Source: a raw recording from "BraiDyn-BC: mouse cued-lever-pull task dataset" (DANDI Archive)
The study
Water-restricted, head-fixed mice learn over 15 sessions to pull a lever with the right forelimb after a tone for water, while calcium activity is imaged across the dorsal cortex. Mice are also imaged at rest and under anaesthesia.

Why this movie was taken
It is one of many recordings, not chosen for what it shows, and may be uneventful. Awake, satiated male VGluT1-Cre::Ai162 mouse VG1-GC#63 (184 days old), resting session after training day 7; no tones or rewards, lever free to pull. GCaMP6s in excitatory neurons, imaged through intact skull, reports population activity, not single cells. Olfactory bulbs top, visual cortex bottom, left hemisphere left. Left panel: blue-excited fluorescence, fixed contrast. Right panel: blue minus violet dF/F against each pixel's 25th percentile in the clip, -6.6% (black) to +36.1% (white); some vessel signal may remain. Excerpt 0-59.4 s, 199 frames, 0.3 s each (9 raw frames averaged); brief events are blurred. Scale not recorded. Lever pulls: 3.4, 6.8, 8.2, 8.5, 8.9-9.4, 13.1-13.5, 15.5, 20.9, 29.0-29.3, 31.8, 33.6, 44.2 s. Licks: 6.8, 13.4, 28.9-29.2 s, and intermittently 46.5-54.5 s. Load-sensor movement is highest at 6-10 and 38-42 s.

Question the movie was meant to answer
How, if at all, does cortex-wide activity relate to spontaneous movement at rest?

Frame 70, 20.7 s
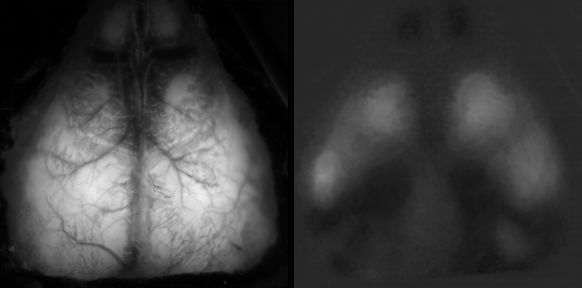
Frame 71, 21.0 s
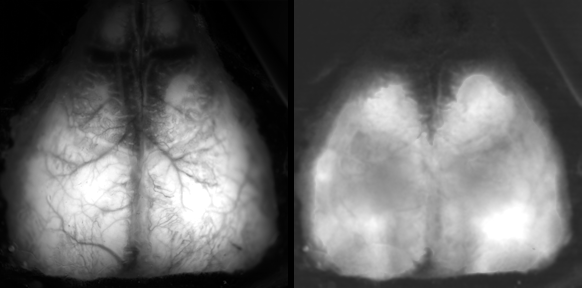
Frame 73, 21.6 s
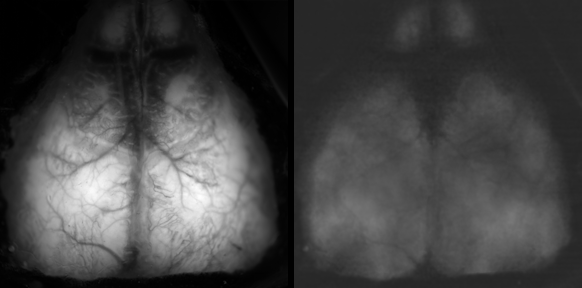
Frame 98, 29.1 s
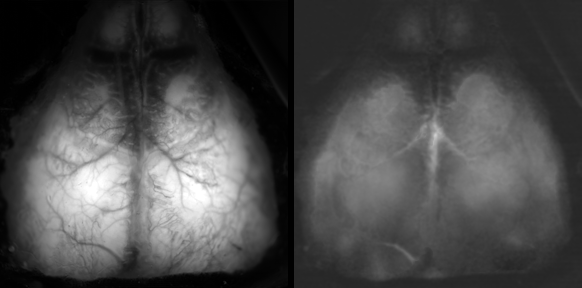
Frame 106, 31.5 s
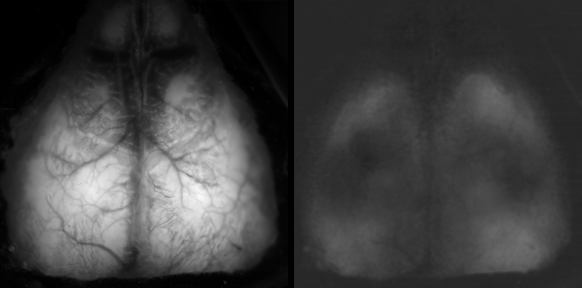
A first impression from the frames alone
A slow retrosplenial-led episode during near-immobility leaves sharply bounded quiet holes in limb cortex. Frames: a midline retrosplenial wedge builds from 23.7 to 27.0 s. By 27.0 s frontal, lateral and visual cortex are active, while paired dark islands occupy the sites that are brightest during body movement at 39-42 s. The bulbs are also among their darkest. Movement is about a tenth of average and no pull or lick is logged. Inference: this looks like an internally driven, default-mode-like state in which limb cortex is selectively left out or suppressed. In other mice retrosplenial cortex is engaged around hippocampal ripples and in drowsiness, so an offline or drowsy event is possible here; unlogged whisking or eye movement is another.

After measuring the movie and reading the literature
Brief cortex-wide waves can leave limb areas quiet
In a nearly motionless mouse, a wave of activity about a second long swept much of the cortex but largely left out two matching patches that are most active when the body moves; similar gaps appear in the other recordings, though most such waves during stillness did include those patches.

The cause of this pattern is untested: face and pupil video, full-rate movement and an electrode were not available here.

The map itself is real. At 26.4-27.6 s a satiated, nearly motionless mouse shows frontal, lateral, retrosplenial and visual cortex bright together around two dark islands over limb/trunk somatosensory cortex. At 26.7 s the surround is about 7-15% above baseline and the islands within 1%. They coincide with the peak of activity during body movement at 39-42 s. They are present in uncorrected blue fluorescence with 70-80% of the contrast and survive other baselines. Frame averaging cannot create a spatial gap, but it limits timing to about 0.3 s.

The account of its timing fails. Retrosplenial cortex gives separate pulses rather than a slow build, and in the main event it reaches half-rise last, by about one frame. The islands are not seen to be suppressed: limb rose 3 points while the surround rose 10-15.

Similar gaps occur in some frames of all five other movies, two of them task sessions. At broad surround peaks limb was near-silent in 7 of 17 during stillness and 4 of 135 otherwise; still exceeded moving at all 27 threshold settings. But 10 of 17 still peaks included limb, only 3 of 13 larger ones spared it, and a looser definition of stillness gives 7 of 32. Limb activity, also after removing the surround's share, follows movement in six of six movies (r 0.39-0.69 for the residual). Lower limb gain in quiet bins has the same sign in six of six but passes a shift test in one. The peaks are pooled from four mice and thresholds were chosen after looking.

I therefore keep a narrow claim: some cortex-wide events leave limb cortex out, more often when these mice are still. The likeliest reason, inferred, is that limb cortex follows body movement. Unseen whisking or eye movement may drive the surround: in one two-photon study an example whisk-without-walk cell group lay in retrosplenial, secondary visual and barrel areas and a walk group in limb areas (PMC11136495). A default-mode or ripple event is weaker, as retrosplenial activity rises with movement in all six movies, but ripple maps also favour medial and visual networks (PMC7096182), so it is not excluded.

The source paper, read by passages, does not report this. Movement-linked limb cortex is established (PMC5883328). What remains new is the bounded, bilateral gap in single events. The dataset's face and pupil videos could test the main rival.

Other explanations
1. Whisking, facial or eye movement drives the bright surround; compatible with the main explanation. For: fast-changing visual, lateral and frontal maps; PMC11136495 has an example whisk-without-walk cell group denser in RSP, secondary visual and barrel cortex, and a walk group denser in motor, limb and V1. Against: frontal and visual cortex are bright here too, bulbs dark. Untested without video. About 45% as contributor.
2. Preparation for the pull and lick at 29 s. For: frontal/lateral activity with dark limb precedes pulls at 3.4 and 20.9 s. Against: 2-3 s early; rec_16130981 has holes at 44.7-47.4 s, next pull 54.7 s. About 15%.
3. Default-mode, drowsy or ripple-linked event. For: PMC7096182 finds strongest ripple-related activation in medial and visual networks, somatosensory not significantly modulated; RSP is the most unusual region here (+2.5 SD). Against: RSP not shown to lead, RSP correlates positively with movement in 6 of 6 movies (0.21-0.77), holes occur in task sessions. No field potential or pupil. About 10%.
4. Active suppression of limb cortex. Against: limb rose 3 points with the main event and 4 in rec_16131016 frames 164-165. For: it stayed near its floor (-4.1 to -3.9) while surround rose 3.5 in rec_16130981 frames 156-157, and fell in rec_16131016 frames 96-98; clipping at black limits the former. About 8%.
5. Blood signal, baseline or display. Against: blue-only contrast in all six movies, survives other baselines. About 3% as sole cause; it contributes to depth.

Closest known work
Nearest: PMC11136495 (opened by passages), pan-cortical two-photon imaging in awake mice. Same: cells correlated with movement/arousal concentrate in M1 and limb cortex; an example whisk-without-walk group lies in RSP, secondary visual and barrel cortex, a walk group in motor, limb and V1. Differs: single cells, no bounded bilateral quiet island in a single still-period event, which is what is left as new here.
PMC7096182 (opened by passages): around ripples medial and visual networks activate most and somatosensory regions not significantly. Same: limb cortex left out. Differs: ripple-locked averages, voltage or glutamate, one hemisphere.
PMC5883328 (opened by passages): running depolarises limb sensorimotor cortex, hyperpolarises barrel and secondary visual cortex. Differs: running, voltage, no still-period events.
PMC9876570 (opened by passages): awake ripples, RSP voltage deactivation common.
PMC11116703 (opened by passages): RSP components prevail in deep anaesthesia, lowest awake.
PMC5328594 (opened by passages): diverse spontaneous motifs in quiet awake mice; no limb-sparing map in passages seen.
All ten searches used; several returned mainly human default-mode papers, so coverage is incomplete.

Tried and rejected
- Subtraction artefact: rejected; blue-only contrast in main and in at least one checked frame of every movie. In rec_16130822 frame 65 left the contrast is absent in both signals.
- Baseline choice: hole survives 5th, 10th, 25th and 50th percentiles; its absolute level does not.
- Saturation, repeated frames: rejected.
- Averaging and excerpting: 9-frame averaging cannot make a spatial hole, but limits onset order to about 0.3 s; load sensor is in 2 s bins, so brief twitches could be hidden; each movie is one minute and still peaks are few (17).
- Retrosplenial lead: not supported.
- Inverse of movement map: rejected (r -0.11).
- Rest-only or satiety-only: rejected, seen in 2 task movies.
- Quiet-bin gain drop: same sign 6 of 6, shift test passed in 1 of 6.
- Hole index against movement in the day-1 rest movie: r -0.24, shift p 0.2.
- My earlier statement that limb stayed flat in the main event: withdrawn, it rose 3 points.

